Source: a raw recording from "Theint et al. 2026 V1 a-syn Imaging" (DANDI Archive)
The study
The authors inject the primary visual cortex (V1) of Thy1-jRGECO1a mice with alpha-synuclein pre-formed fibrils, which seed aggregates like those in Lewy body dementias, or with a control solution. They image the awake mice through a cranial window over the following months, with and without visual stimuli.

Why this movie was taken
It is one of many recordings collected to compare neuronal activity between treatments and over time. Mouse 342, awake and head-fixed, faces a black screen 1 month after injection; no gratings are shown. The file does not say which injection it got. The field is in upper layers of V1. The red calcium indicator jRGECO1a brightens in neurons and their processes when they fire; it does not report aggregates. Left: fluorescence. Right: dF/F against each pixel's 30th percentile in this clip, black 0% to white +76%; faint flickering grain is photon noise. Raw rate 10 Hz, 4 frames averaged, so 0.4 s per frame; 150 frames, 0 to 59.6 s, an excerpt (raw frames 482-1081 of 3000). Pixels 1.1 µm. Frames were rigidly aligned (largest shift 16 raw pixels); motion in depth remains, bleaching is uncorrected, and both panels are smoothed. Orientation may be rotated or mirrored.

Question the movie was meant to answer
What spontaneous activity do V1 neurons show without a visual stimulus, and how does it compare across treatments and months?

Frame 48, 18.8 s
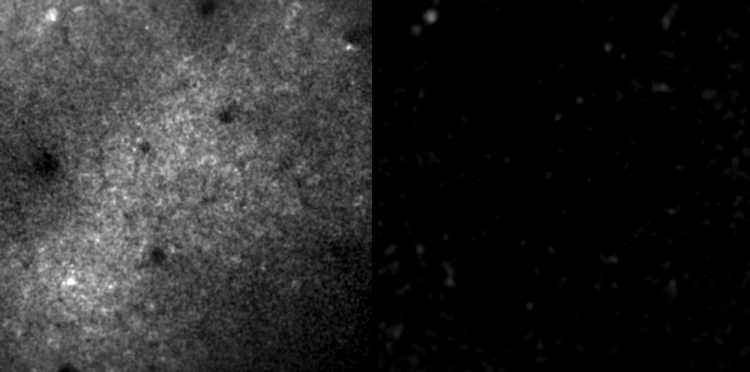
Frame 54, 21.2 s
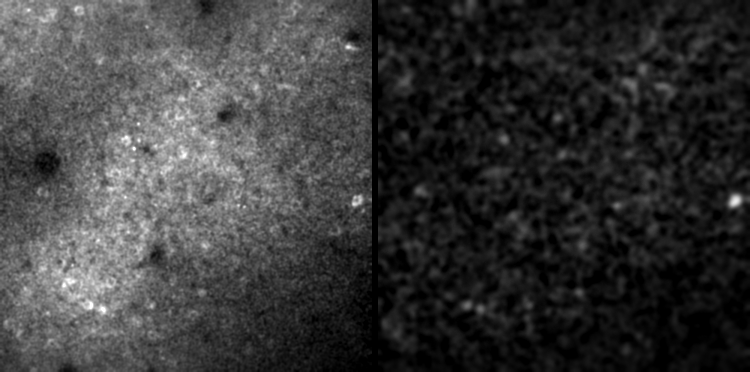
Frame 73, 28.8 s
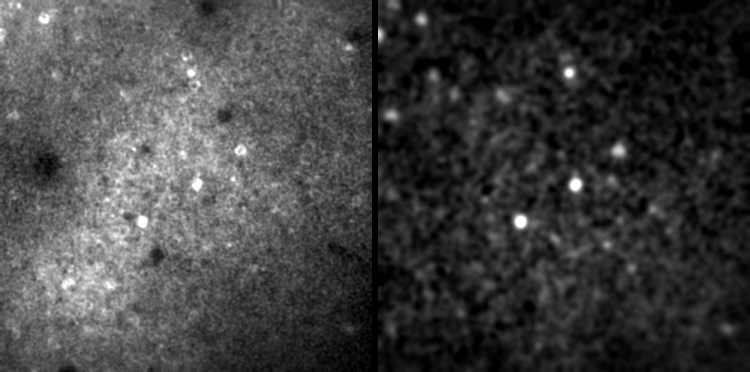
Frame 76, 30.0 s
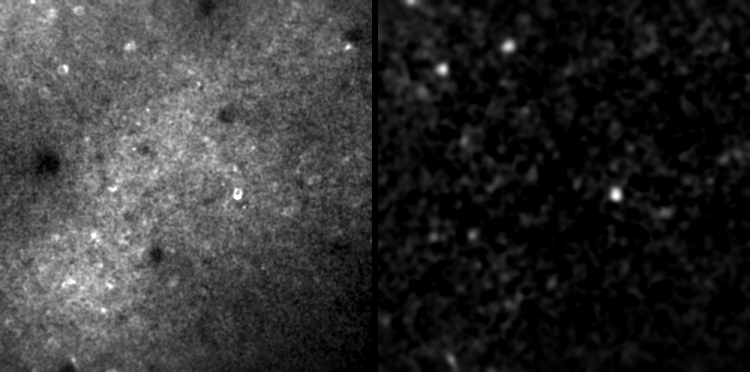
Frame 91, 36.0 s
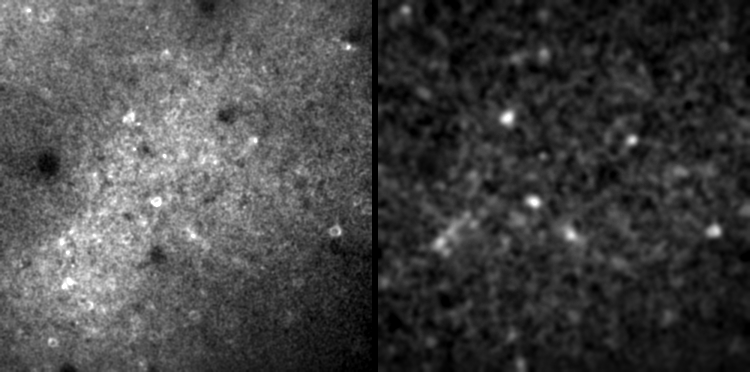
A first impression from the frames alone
One corner neuron appears to stay above baseline in several of the population troughs. Seen: in the displayed quiet frames at 18.8, 38.8, 49.2 and 59.6 s, a source at nearly the same corner site remains when almost everything else is at or below baseline. It is faint at 38.8 s and strong at 59.6 s. The notes describe it separately at 18.8 and 59.6 s without linking them. Inference: it could be a neuron whose firing is independent of, or opposed to, the shared drive. Such weakly coupled 'soloist' neurons are known in cortex. The plain alternative is that a strongly labelled soma contains a smaller neuropil fraction, so the trough hides it less.

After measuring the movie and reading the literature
One neuron often brightens when its neighbourhood dims
In one minute of recording from an awake mouse's visual cortex, one corner neuron was bright in 7 of 10 moments when the surrounding tissue dimmed, but most of its own flashes came at other times, so it may be loosely tied to its neighbours rather than opposed to them, or partly a coincidence.

What is missing comes first. The full raw recording, the same cell in another session, and running or pupil records were unavailable or failed, and no null for picking the most extreme cell was run. The claim therefore covers one cell in one minute.

The first reader saw something stay lit at the upper corner when the field went dark. Two touching neurons sit there. B is lit, at the same place, in 7 of 10 troughs; at frame 115 the bright cell is A.

B does not merely persist. Uncorrected, it rises from 265 to 293 units in the 15 dimmest frames while nearby tissue falls from 193 to 175. A steadily bright soma keeps its brightness and a ring-shaped neighbour loses 8%. The plain explanation, a bright cell less hidden by haze, fits that other soma and not B.

Correlation with the field depends on background removal: -0.44 full, -0.37 partial, -0.17 and borderline with none. B is lowest of 48 strongly active sources. Both halves and all quadrants agree.

Several results count against strong opposition. Only 5 of 14 listed B events peak within a frame of a trough, and some lie near field peaks. The shift tests on trough brightness are passed narrowly. Subtraction pushes many sources negative: 9 of 108 reach the limit, and a steady soma scores below B. Regressing out image match, shift and trend leaves -0.32 with subtraction but -0.08 without; coupling to other somata is -0.19.

Could processing have made it? Averaging four raw frames blurs timing below 0.4 s but cannot make B rise. Rigid alignment leaves depth motion, and B is brighter when the image matches its mean; yet in the trough map B is by far the strongest local change and still structures do not change beyond chance. The dF/F panel's baseline was avoided by measuring the fluorescence panel. The 60 s excerpt is the real weakness: with ten troughs, coincidence is plausible.

None of 5 other movies, 4 of them a fair test, holds an equally opposed active cell. B could not be found again in the same mouse.

The nearest paper opened, PMC6557841, reports a range from choristers to soloists in mouse V1; others opened concern macaque ON-OFF states (PMC13171287) and running (PMC5030095). What would be new is only the rise during dips. The source paper was unavailable.

The observation holds for most troughs. 'Independent of the shared drive' is the better supported half of the interpretation; 'opposed to it' is possible, about 15%. The cause is untested.

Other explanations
1. Chance overlap of a bursty neuron with ten troughs, noticed among about 100 sources, about 25%. For: 9 of 14 events away from troughs, narrow margins, borderline raw value, no most-extreme-source null. Against: 0 of 131 shifts and z about -4 with subtraction.
2. Small neuropil fraction or over-subtraction (the reader's plain alternative), under 5% as sole cause. It does explain the steady soma at (71,280), raw 333 in troughs against 334 otherwise, and it inflates B's coefficient. Against: B's raw signal rises.
3. Movement in depth, about 7%. For: B correlates with image match (+0.48), depth motion remains, the relation is stronger in poorly matching frames when those are compared separately. Against: in the trough-minus-rest map B is by far the strongest local change (a few others, including the steady soma near (71,280), are visible); still structures stay within the null range; residual in-plane shifts do not correlate with B.
4. Spillover from A, under 3%: A is +0.20 (raw +0.48), the wrong sign; B's two halves agree (r 0.59).
5. Optical or blood-related dimming: vessels and the dark corner also drop 7-8%. It could make the troughs something other than neuronal silence but not raise B. Untested.

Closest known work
Nearest opened: PMC6557841 (passages), two-photon imaging of mouse V1 upper layers: pyramidal cells range from choristers to soloists and one somatostatin subtype is network-uncoupled. Same area and method. What is left as new is only a rise during neuropil dips, in one cell; the passages read describe uncoupled, not anti-coupled, cells.
PMC13171287 (passages): macaque V1/V4, soloists couple less to ON-OFF transitions; electrophysiology, no trough-active cell in the passages read.
PMC5030095 (passages): mouse V1 in darkness, excitatory cells largely unresponsive to running, some somatostatin cells reduced. It makes opposite state preference possible but refers to running, not troughs.
PMC8853659 (passages): human arousal and MEG power; not close.
Leads from memory, not opened because unavailable: PMC4449271 and PMC6525101. One search for down-state-active neurons gave no close match.

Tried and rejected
First peak detection merged B with A, so its 'B entry' line is really A; fixed by smaller spacing. Ranking by background subtraction alone was rejected because steady bright cells then look opposed, e.g. (71,280). Depth motion, in-plane shift and spillover were tested and did not account for the local change at B. Matching the cell in rec_16235956 failed. Two literature searches were refused for lack of quota.

